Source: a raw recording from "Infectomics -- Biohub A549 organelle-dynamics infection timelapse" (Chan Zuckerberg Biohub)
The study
Live A549 human lung adenocarcinoma cells carrying fluorescent reporters are filmed by light-sheet fluorescence and label-free microscopy, to follow organelles during virus infection. With this marker there are 45 dengue fields (five wells) and 9 uninfected control fields (one well). Fields of one well can overlap, so they are not independent replicates.

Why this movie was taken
It is one field of the dengue set (MOI 5), not chosen for what it shows, and may be uneventful. Left panel: fluorescence, green = SEC61B (endoplasmic reticulum), magenta = pAL40 (viral infection reporter). From general knowledge, not the record, flavivirus sensors of this kind are anchored in the endoplasmic reticulum and move into the nucleus once the viral protease cuts them. Right panel: label-free phase of the same field, one plane. 67 frames, 30 min apart, 3 h to 36 h after infection (taking the archive's 'hours post perturbation' as the first frame); 0.227 µm per pixel. Fluorescence is a projection that may not span the cells' whole depth, shown at fixed contrast with gamma 0.7; the brightest parts can saturate. Bleaching, drift and focus are uncorrected.

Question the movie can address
What, if anything, changes in the endoplasmic reticulum marker, the infection reporter and the cells' shape over this period, and when, cell by cell?

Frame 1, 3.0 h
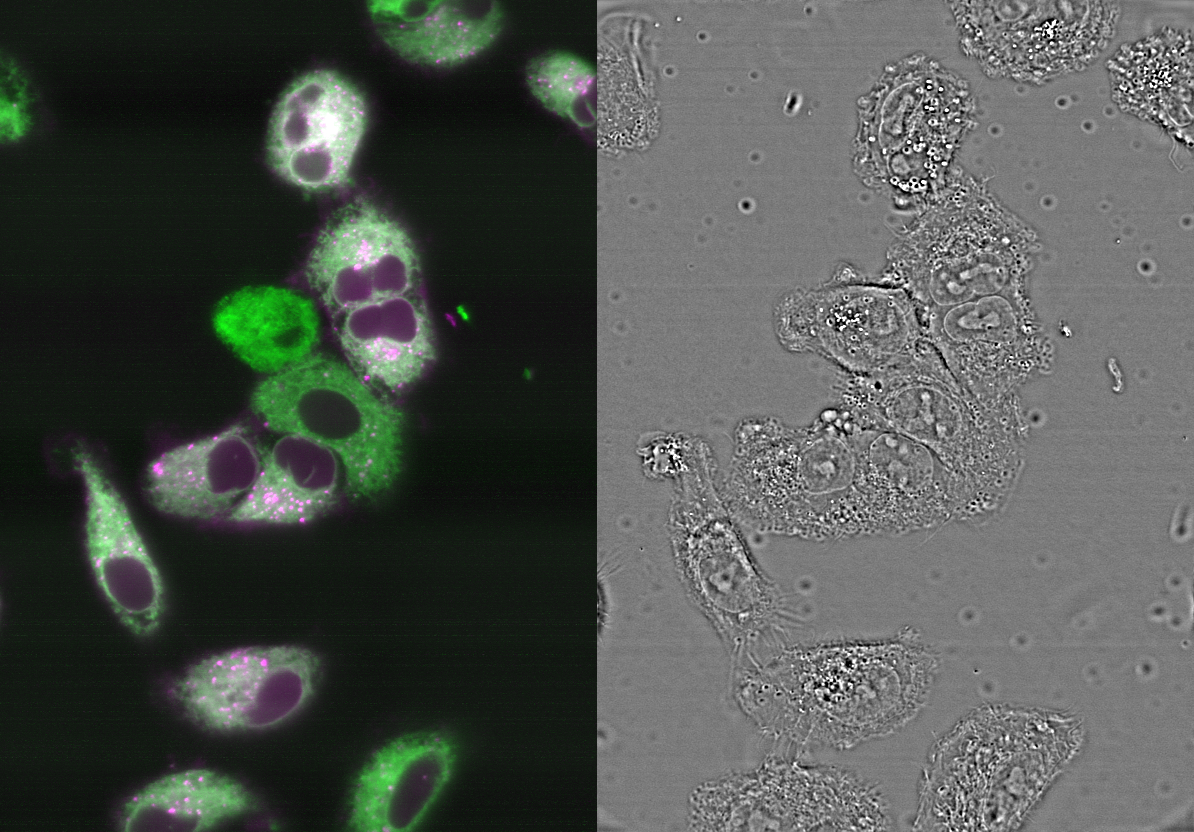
These A549 cells are epithelial-derived lung tumour cells whose endoplasmic reticulum (ER) runs from the nuclear envelope to the periphery. SEC61B, a subunit of the channel that threads new proteins into the ER, marks that network. Dengue depends on it: in other work, the viral genome is translated at the ER, the viral protease cuts the polyprotein there, and RNA replicates in pockets of ER membrane. If pAL40 is an ER-anchored sensor, as in a published dengue reporter (PMC9640912), that protease should free its fluorescent part to enter the nucleus, so the movie tests when each cell switches, and whether its ER reorganizes.

At 3 h the cells look intact and mostly pre-switch. SEC61B outlines nuclear rims and a fine reticulum, and pAL40 overlaps it while nuclei stay much dimmer. The ER is not uniform even now: in the two stacked cells above the cluster, SEC61B and pAL40 puncta crowd against one indented face of the nucleus, and a very bright SEC61B mass lies beside the paired nuclei of the uppermost cell. This is the baseline for judging later ER masses. The faint nuclear pAL40 is perhaps slight leakage or out-of-focus light, and its bright puncta are probably lysosomes or aggregates. Expression is uneven: the compact, SEC61B-rich cell in the central cluster has almost no pAL40 and its larger neighbour little, so infection there could go unreported. Phase shows adherent cells with clear nucleoli, granules and thin adhesion fibres, and no obvious cell death.

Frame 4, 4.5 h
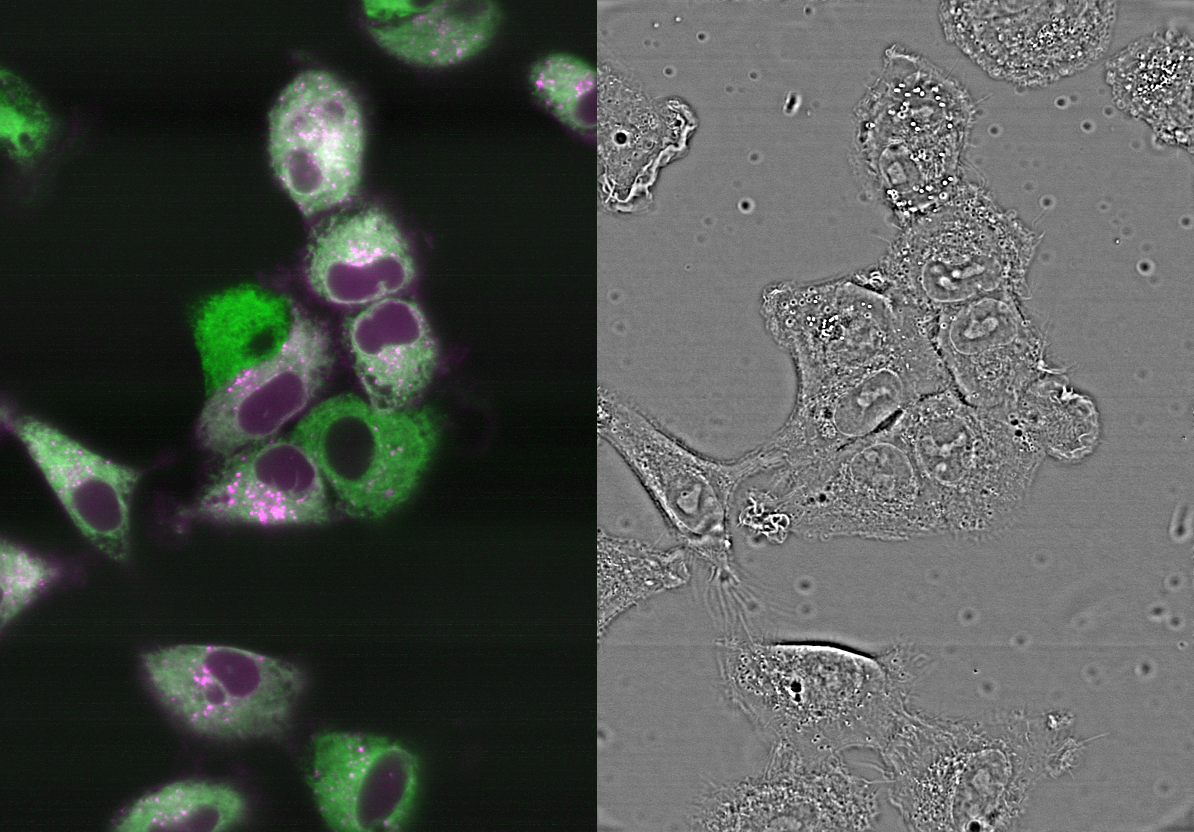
The cells are crawling and exchanging neighbours, while no nucleus has visibly gained pAL40, so there is still no sign that viral protease has cut the sensor. One cell at the cluster's lower edge moves stepwise up beside the SEC61B-rich cell, wedging against its larger neighbour by 4.5 h. Phase shows ruffled lamellipodia, probably pushed out by actin assembly, and the elongated cell draws away from the cell below, leaving taut retraction fibres. This is ordinary A549 motility at low density; nothing ties it to dengue.

SEC61B still forms nuclear rims and a reticulum that deforms with each moving cell. Faint nuclear pAL40 appears to follow expression: the low-expressing large cell has a nearly black nucleus, which favours a baseline over infection. pAL40 puncta gather beside the nucleus in the isolated lower cell, as lysosomes do when carried along microtubules. A small SEC61B-rimmed compartment there may be a nuclear lobe or micronucleus turned into view.

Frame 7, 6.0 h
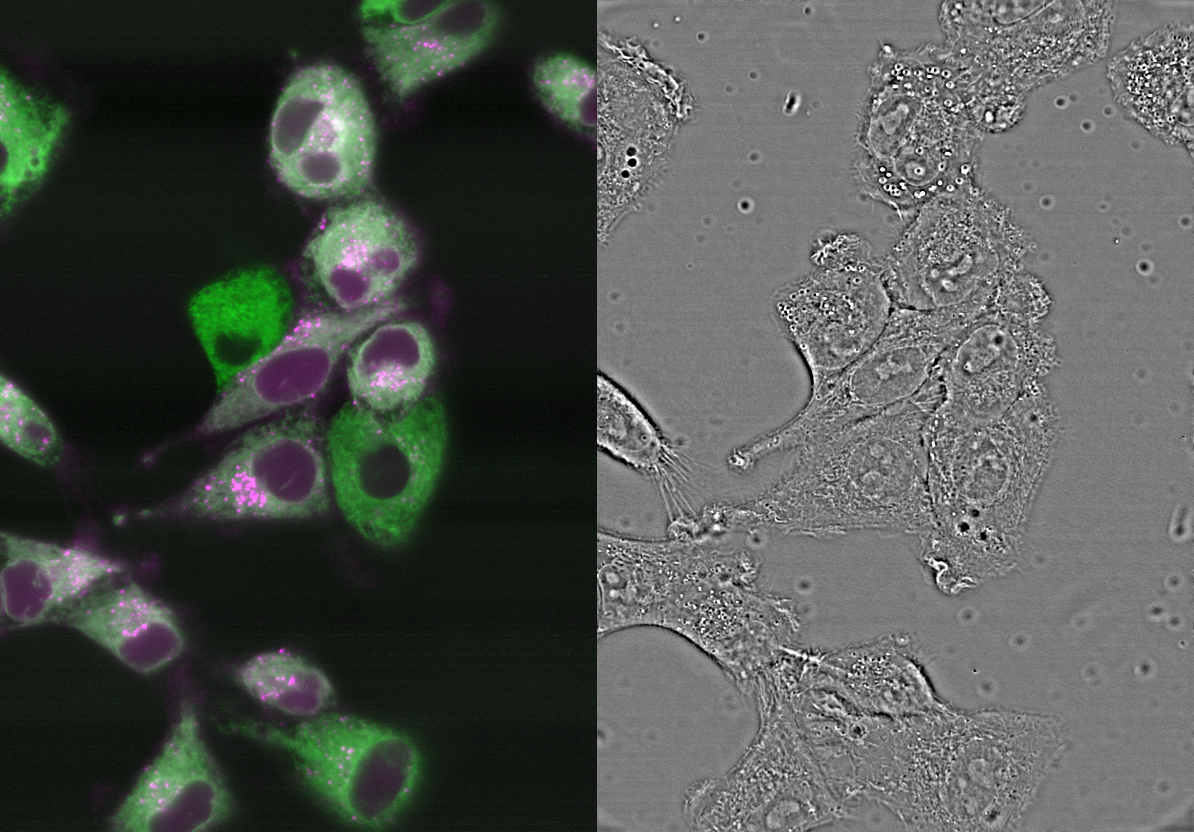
The isolated lower cell divides, so the cell-cycle machinery was still working two to three hours after the movie began. By 5.0 h it has rounded up, its nuclear envelope has opened, and SEC61B is packed into layers around a dark central zone, probably aligned chromosomes that exclude ER. By 5.5 h two daughters are joined by a thin bridge; by 6.0 h both have flattened and one has crawled against a neighbour. pAL40 puncta, seen on both sides of the chromosomes, pass to both daughters, as expected of many separate organelles. The small rimmed compartment noted earlier may still be visible at 5.0 h, which would favour a micronucleus or vacuole over a nuclear lobe.

The daughters' nuclei regain only the faint pAL40 seen elsewhere. Division mixes nuclear and cytoplasmic contents, so this is not evidence of cleavage, and no other nucleus has switched. Cells in the cluster elongate and draw out thin tails, continuing ordinary motility.

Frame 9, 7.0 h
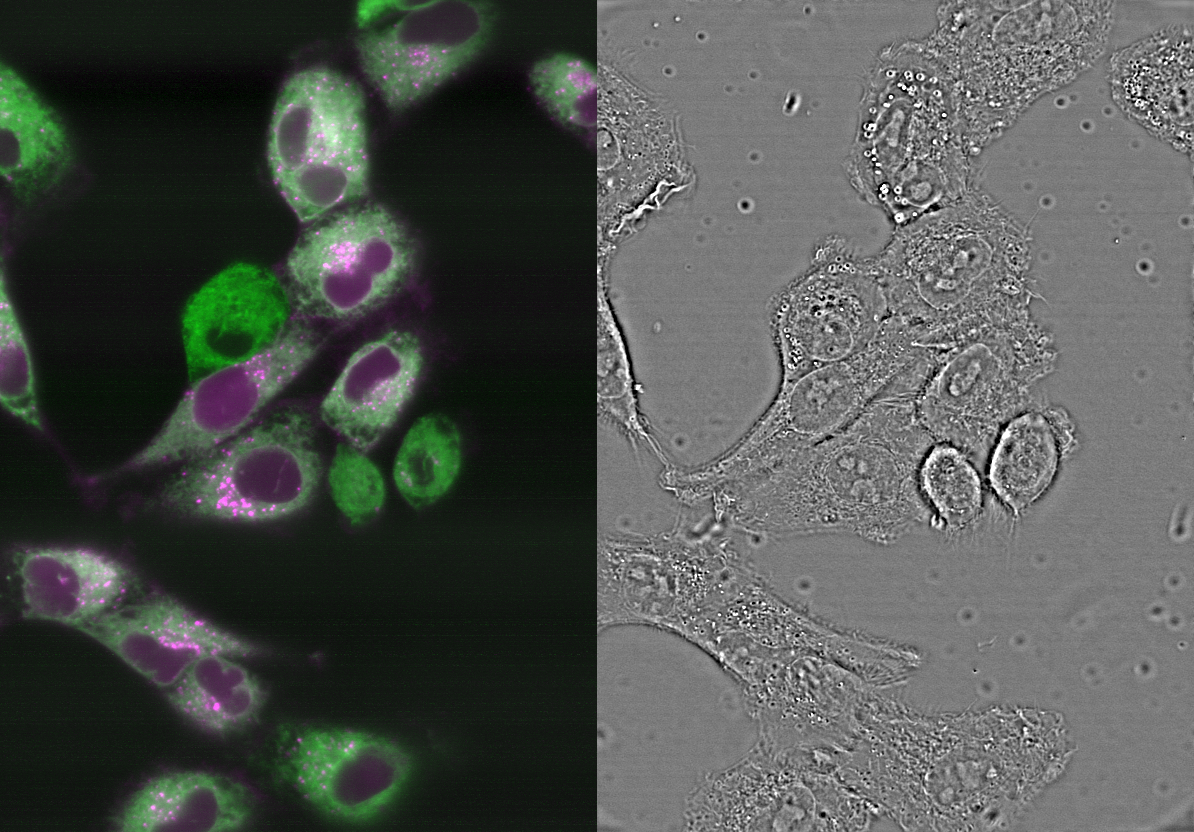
A second cell now divides, this time the large, SEC61B-rich cell with little pAL40, so the cell cycle is still running in another part of this field. It was spread at 6.0 h. By 6.5 h it has rounded, anchored by radiating retraction fibres, with its ER around a bar-shaped, SEC61B-poor zone that is probably the metaphase chromosome plate. By 7.0 h two compact daughters have separated and one is blebbing, as cells often do when the actin cortex contracts unevenly after cytokinesis. Their low pAL40 will make any switch dim.

The first pair, apparently, has come back together: the separate lower daughter crawls up against its likely sister. Their nuclei enlarge, consistent with chromatin decondensing and nuclear import resuming, and both are lobed, one deeply. Their nuclear pAL40 stays near baseline. The elongated cell in the cluster is different: by 7.0 h its nuclear pAL40 is nearly twice its 3.0 h level, while the nucleus of its lower neighbour and those of the two stacked upper cells hold steady. This may be the first cleaved sensor reaching a nucleus, although the cell is also changing shape, so it must keep rising to count. SEC61B shows no reorganization beyond division and crawling.

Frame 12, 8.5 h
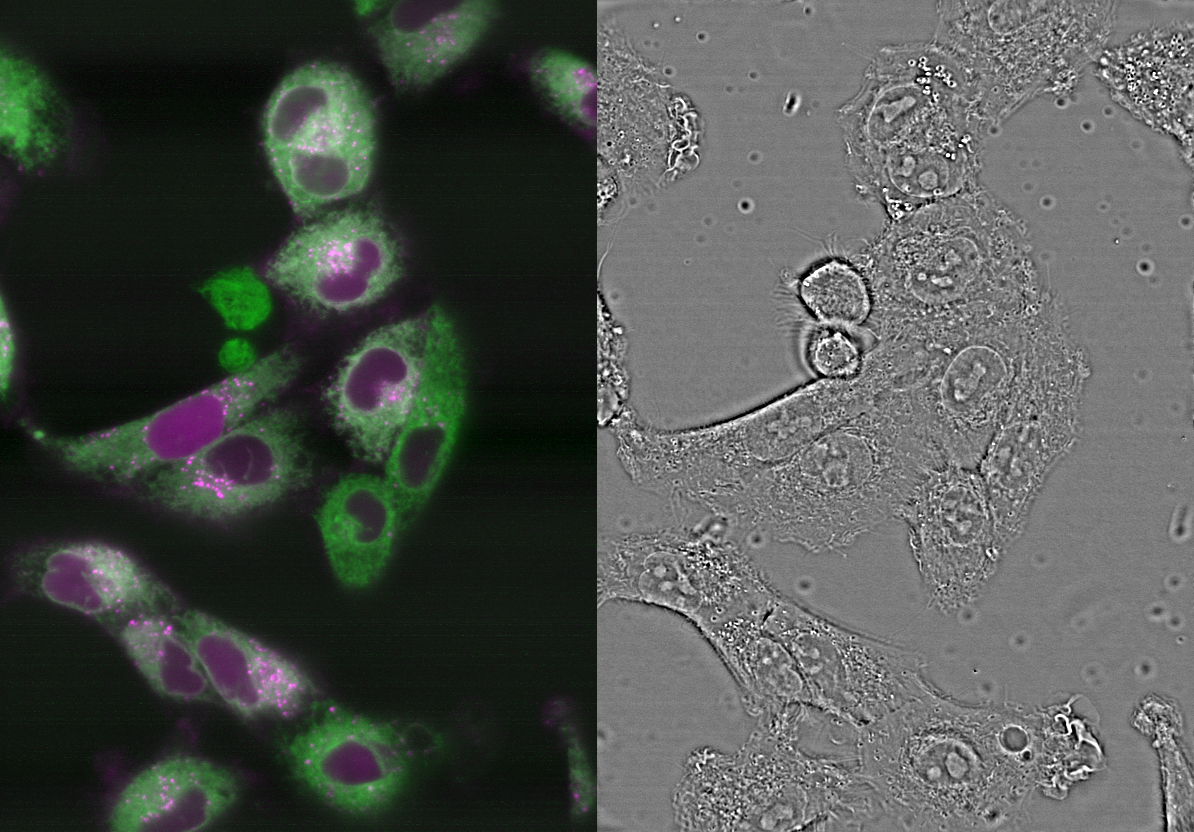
The elongated cell in the cluster is the first strong candidate for sensor cleavage. Its nuclear pAL40 keeps rising to nearly three times its 3.0 h level by 8.5 h, while its lower neighbour's nucleus and those of the two stacked upper cells stay flat. The SEC61B-rich cell at the bottom, from a dimmer start, rises with it, to about twice its 3.0 h level. That fits viral protease freeing the sensor's fluorescent part for nuclear import in at least two separate cells. The first cell's nucleus shifting in depth as it stretches could contribute, so the rise must persist or grow to count. SEC61B shows no accompanying reorganization, and phase shows no damage.

A third division begins: the compact, SEC61B-rich cell rounds up by 8.0 h, its ER around an elongated dark zone, probably chromosomes, and forms two daughters by 8.5 h. One looks much smaller, from unequal cleavage or different depth. The second pair has meanwhile re-spread with SEC61B-rimmed nuclei, one curved, and little pAL40. The bottom cell ruffles beside a large round vacuole, probably a macropinosome formed from folded membrane.

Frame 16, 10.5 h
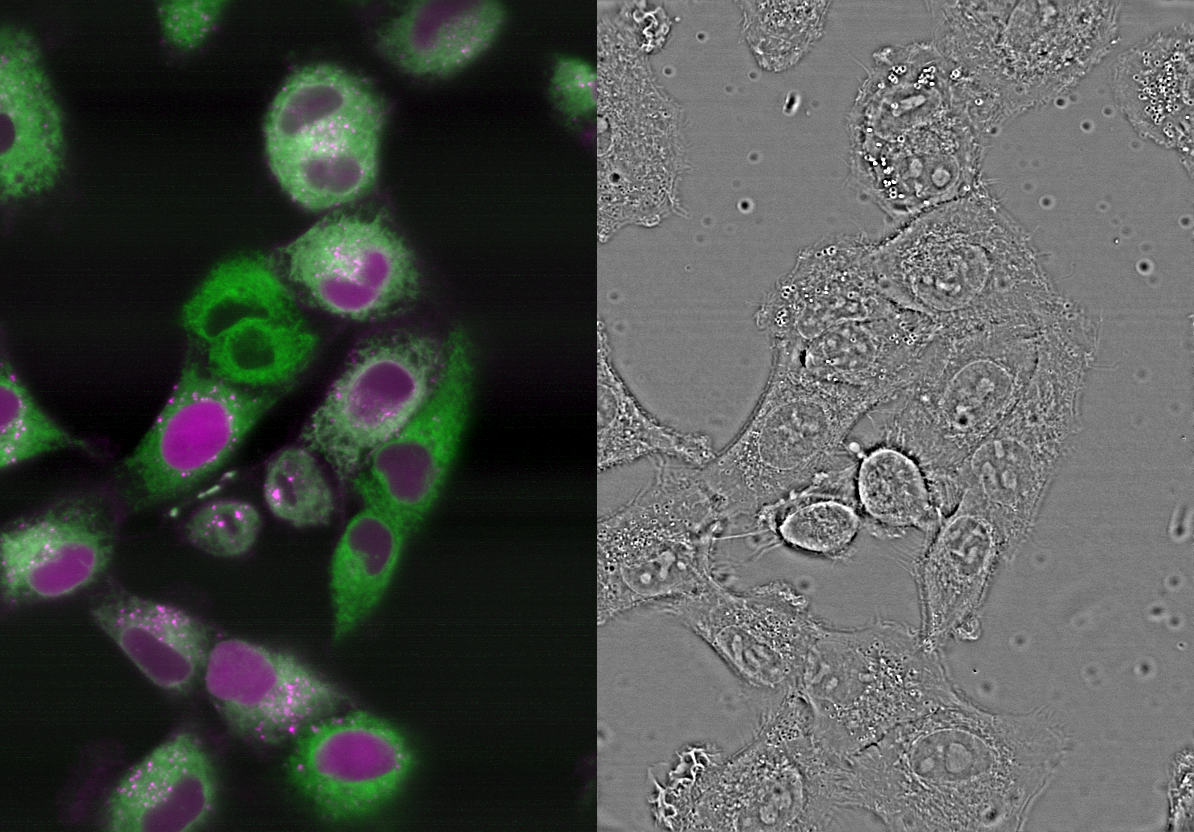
The elongated cell now looks like a genuine sensor switch. Its nuclear pAL40 keeps rising to about four and a half times its 3.0 h level by 10.5 h, while the pAL40 once overlapping its SEC61B network fades relative to SEC61B. That shift from ER to nucleus is what viral protease cutting the sensor should produce, and a nucleus merely shifting in depth explains it poorly. The puncta stay behind, and SEC61B shows no obvious collapse or clustering. The SEC61B-rich cell at the bottom, whose vacuole is gone by 9.0 h, switches alongside it: its nucleus is dimmer in absolute terms but has gained about as much in proportion, and its ER pAL40 also fades. Its neighbour and the cell beneath the paired-nucleus cell begin to follow, each up by about half since 8.5 h. Even the second pair's daughters, with little sensor to cut, have nuclei about twice as bright as at birth and now brighter than their ER.

The first switched cell's lower neighbour, still unswitched, divides. A SEC61B thread crosses its nucleus until 9.5 h, probably a nuclear envelope fold; by 10.0 h the envelope is breaking up, and by 10.5 h two rounded daughters have formed, leaving beaded retraction fibres. The third division's daughters have re-spread to similar sizes, so their earlier inequality was probably depth, not unequal cleavage.

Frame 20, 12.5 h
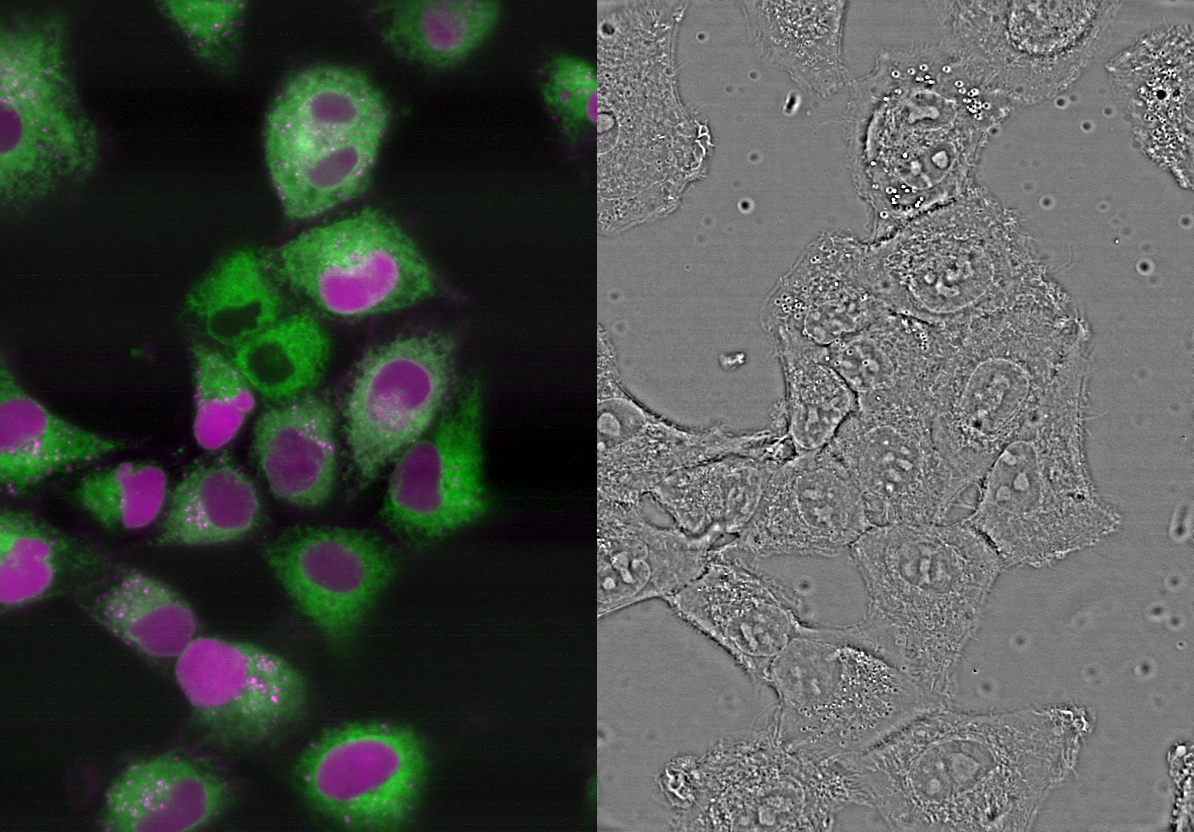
The switched elongated cell divides, and its mitosis tests the sensor reading. At 11.0 h its nuclear envelope has opened and concentrated nuclear pAL40 has spread through the cell, as a soluble fragment should once that barrier is lost. Two rounded daughters follow by 11.5 h. By 12.0 h both nuclei are intensely pAL40-positive again, so the signal is probably re-imported, cleaved sensor. The unswitched neighbour's daughters, reforming nuclei over the same period, regain only dim pAL40, so division alone does not explain it. Protease activity evidently has not blocked division here, and both daughters inherit the switched state. Their nuclei are lobed.

More cells switch, at different times: the cell beneath the paired-nucleus cell and the lobed-nucleus cell at the left edge gain strong nuclear pAL40 while losing it over the ER, and the lower puncta-rich cell follows more gradually. The second pair's daughters, below and to the right of the cluster, continue a faint version of the same shift: by 12.5 h their nuclei are nearly three times as bright as at birth and about four times brighter than their ER. Their low brightness therefore reflects how little sensor they make, not absence of cleavage. The compact low-pAL40 sisters have almost no sensor and remain uninformative, and SEC61B shows no infection-specific rearrangement.

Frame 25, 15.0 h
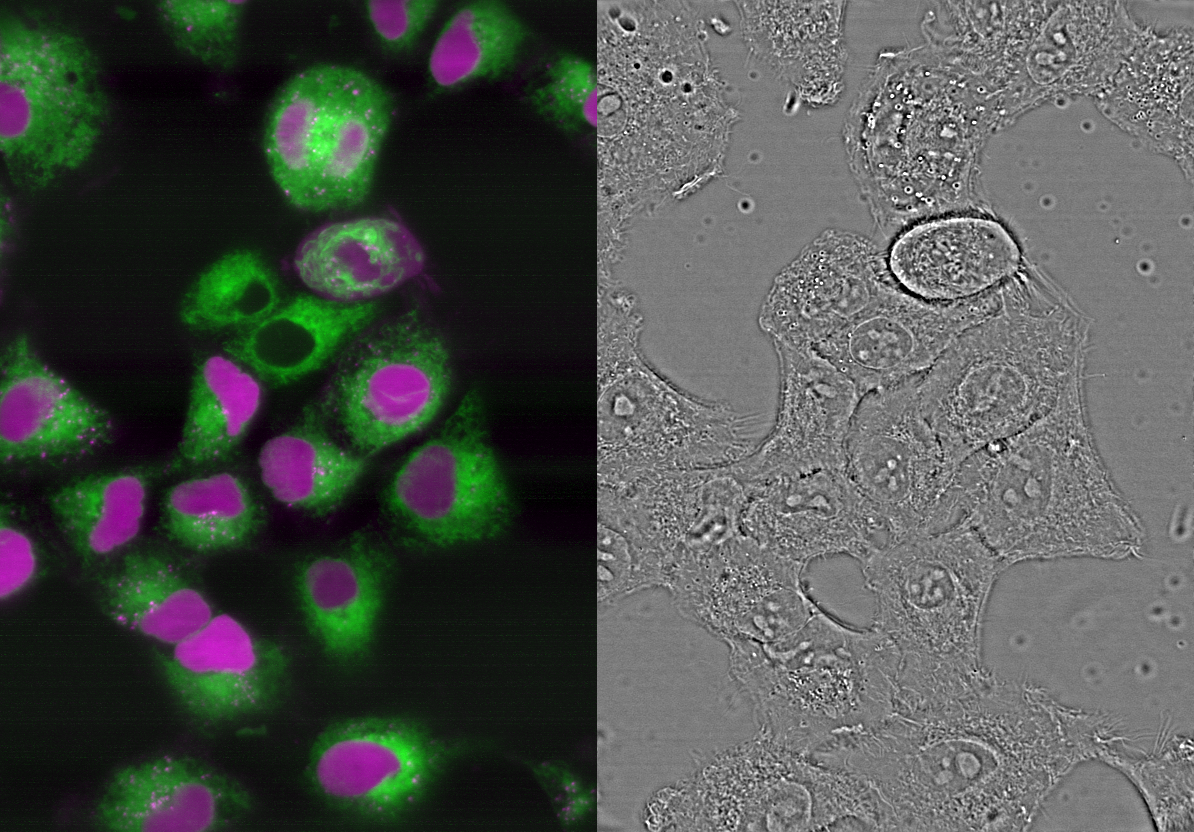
Cleavage of the sensor is spreading cell by cell. The two puncta-rich central cells, apparently the unswitched neighbour's daughters, gain nuclear pAL40 from about 13.5 h and lose it over their ER by 15.0 h. Their similar timing could reflect virus inherited from their mother, though separate infection is possible. The large cell to their right, the upper-left cell and the upper cell of the lower pair also gain nuclear signal. The cell below the cluster and its sister at the right stay dim beside these, but their nuclei keep brightening and their ER has lost nearly all its pAL40, so they too have switched. The compact low-pAL40 sisters remain uninformative.

A second strongly switched cell, beneath the paired-nucleus cell, enters mitosis. SEC61B threads, probably envelope folds, cross its nucleus before it rounds by 15.0 h; ER then swirls around a central zone and freed pAL40 fills the cell. The right-hand cluster cell now shows similar folds. A cell at the top edge has probably divided, giving two pAL40-rich nuclei.

SEC61B brightens again between the paired nuclei by 14.5–15.0 h. A mass there was just as bright at 3–4 h and had dimmed by 8–10 h, so this is a return rather than a new structure, and changing cell thickness could explain it.

